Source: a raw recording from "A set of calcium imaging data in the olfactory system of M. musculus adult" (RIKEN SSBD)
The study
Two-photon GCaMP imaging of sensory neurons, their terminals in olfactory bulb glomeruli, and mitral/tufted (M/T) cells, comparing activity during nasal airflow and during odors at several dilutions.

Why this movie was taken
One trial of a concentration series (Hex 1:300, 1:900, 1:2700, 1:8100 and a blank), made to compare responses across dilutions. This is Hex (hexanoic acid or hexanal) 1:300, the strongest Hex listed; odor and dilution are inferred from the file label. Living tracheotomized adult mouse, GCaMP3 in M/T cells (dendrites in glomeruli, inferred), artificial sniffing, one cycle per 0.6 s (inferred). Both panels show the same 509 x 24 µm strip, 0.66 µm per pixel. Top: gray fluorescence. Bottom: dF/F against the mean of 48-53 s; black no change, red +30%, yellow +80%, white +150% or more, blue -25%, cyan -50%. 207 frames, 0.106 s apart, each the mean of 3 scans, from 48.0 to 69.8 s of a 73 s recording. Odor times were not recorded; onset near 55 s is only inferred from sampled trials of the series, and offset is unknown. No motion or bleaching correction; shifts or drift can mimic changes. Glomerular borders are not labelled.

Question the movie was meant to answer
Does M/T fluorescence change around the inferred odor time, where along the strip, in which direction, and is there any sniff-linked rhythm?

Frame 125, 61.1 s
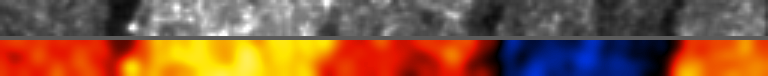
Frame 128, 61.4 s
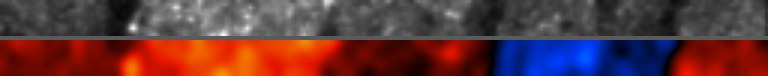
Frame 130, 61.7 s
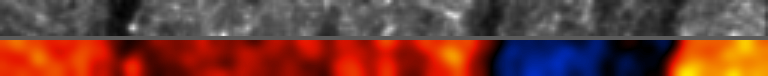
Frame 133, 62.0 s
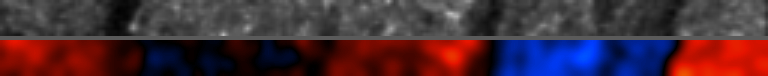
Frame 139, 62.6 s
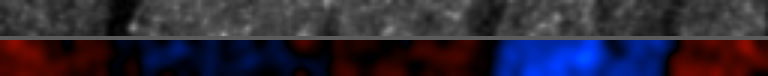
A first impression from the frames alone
The strongest, earliest glomerular response shuts off first, while weaker neighbours keep pulsing. Frames: M/T calcium in the broad patch falls from about 75% at 61.1 s to 40% at 61.4 s, 17-20% at 61.7 s and near zero at 62.0 s, missing its next sniff pulse. The flanks (30-38%) and far patch (nearly 60%) give a pulse at 61.7 s and a weaker one at about 62.25 s. The notes report the same divergence at all doses. Established knowledge: a more sensitive receptor should respond longest as odor clears. Per the notes, dilution cuts the broad patch's gain only from about 65 to 46%, but the flanks' from about 26 to 8%, so the broad patch looks less dependent on high odor levels. Inference: simple washout predicts the opposite order of offset. Active inhibition at odor end, rapid sensory adaptation revealed by falling odor, a second component driving the flanks, or an airflow-switch response could explain it. The trials are single, and dose is confounded with order.

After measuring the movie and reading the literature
Strongest smell patch stops first, neighbours linger
In all four odor trials from one mouse, the most strongly active patch of the smell centre went quiet about a second before three neighbouring regions, which gave another full pulse and two or three fading ones; the same neighbours also reached full response later when the odor began, so they may simply be driven later and for longer, but the cause was not tested.

At odor end the strongest glomerular patch in this strip falls silent while its neighbours carry on. This holds in 12 of 12 region-trials: three regions at four dilutions, one trial each, in one mouse. At 1:300 the broad patch gives its last pulse at 61.1 s and is at baseline by 62.0 s; both flanks and the far patch give a full pulse at about 61.7 s, then fading pulses at 62.3 and 62.8-62.9 s. The blank does not show it.

The processing did not make it. Each frame is a 0.106 s mean, against lags of 0.74-1.69 s. Raw gray, inverted gamma and an added detector offset give the same lags within one frame. Motion, saturation and repeated frames are negligible, and blur would have the wrong sign. Only an excerpt of each recording was seen and the strip is narrow, so slow drift outside this window and glomeruli outside it are unknown.

The cause is untested. No odor trace, sensory-input imaging, inhibitor block or randomized order exists. One clue is that the neighbours are also later to fill at onset: they reach half-plateau after the broad patch in 12 of 12. At 1:8100 the first sniff moves the broad patch by 59% and the others by 1-2%. But at 1:300 they respond in the same sniff, and offset lag exceeds onset lag in 11 of 12. So I withdraw a fixed one-sniff delay. A drive that builds up and clears slowly fits best, with two more free parameters than an instant copy.

Some measurements go against that reading. The late regions are more strongly sniff-modulated than the broad patch and peak earlier in the cycle, opposite to what is reported for odorants converted in the nose. The pulse just after the broad patch stops is above the preceding mean in 11 of 12, against 38% of mid-odor pulses, although only 5 of 12 exceed 2 SD and one is clearly below. The broad patch undershoots in three of four trials. Inhibition between patches could explain both, so a circuit contribution remains open.

The first reader's point that plain washout predicts the opposite order is fair, but it assumes one odor concentration shared by all receptors.

Nearest opened paper: PMC6397951 already shows quickly declining and prolonged glomeruli for aldehydes including hexanal. What may be new is the paired onset and offset lag across doses and the overshoot in M/T signal. The probable source paper could not be read, so even this may be in print. A new case of a known kind.

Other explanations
1. Bulbar circuit alone (about 25%): B restrains the others and releases them; B is itself inhibited at offset. For: overshoot 11 of 12 against 38% of null pulses; B undershoot in 3 of 4 doses and weak airflow rhythm in 2 of 4. Against: only 5 of 12 overshoots exceed 2 SD; release alone does not readily give a tail of 2-3 sniffs. Causality untested.
2. Single odor washout, same concentration everywhere, differing sensitivities (about 14%): dose-dependent onset of the weaker regions fits this. Against: the regions that need more odor end last in 12 of 12, and B still reaches 81% plateau at 1:8100. Inhibition of B at low residual odor could invert the order, so not excluded.
3. Sensory adaptation in B unmasked by falling odor (about 8%): B declines only modestly during odor (127 to 102% at 1:300). Untested.
4. Airflow-switch or imaging artefact (about 3%): blank changes are about 10% and B goes UP after the switch; motion negligible.
Indicator decay is not the cause of the difference: B falls from 99 to -8% in about 0.74 s and neighbours show renewed pulses.

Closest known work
Nearest: PMC6397951 (opened): aliphatic aldehydes including hexanal in mouse bulb; widefield GCaMP6f maps show some glomeruli declining quickly after odor offset and others staying active or peaking long after, and responses needing one or more inhalations to peak; odor delivery checked with a photoionization sensor (about 100 ms delay). Same: quick versus prolonged glomeruli. Differs: mainly juxtaglomerular cells, no pulse-by-pulse artificial sniffing; the passages read give no paired onset/offset lag across doses. Left as possibly new: that pairing and the overshoot in M/T signal.
PMC13684750 (opened; preprint): ester/aldehyde metabolism delays acid-sensitive glomeruli by about 50-200 ms with weak sniff modulation. The 1:300 onset lag here (0.11-0.32 s) is near that range, the weaker-dose lags are mostly longer, and modulation is stronger, not weaker.
PMC3578271 (opened): juxtaglomerular OFF cells, responding at offset.
PMC6826284 (opened): spatial test of the chromatographic theory, judged implausible as a code; passages read do not treat offset timing.
PMC7378796 (opened at two terms): sniff locking; used for the Iwata reference.
PMC11908152, PMC6597857: abstracts only, not opened.

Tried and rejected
Motion, repeated frames, saturation. Spill-over from B: wrong sign. Airflow switch: blank moves B the opposite way. Display transform: lags are unchanged, within one frame, using raw gray, inverted gamma, or an added detector offset. A fixed one-sniff delay, which I first favoured: rejected, since offset lag exceeds onset lag in 11 of 12, the 3-SD onset lag at 1:300 is only 0.11-0.21 s, and delay without a tail leaves L at R2 0.54-0.66 at weak doses. Simple metabolite storage: modulation came out opposite. Universal overshoot: fails for Rf at 1:300. Butyric-labelled trials of this mouse were not available.

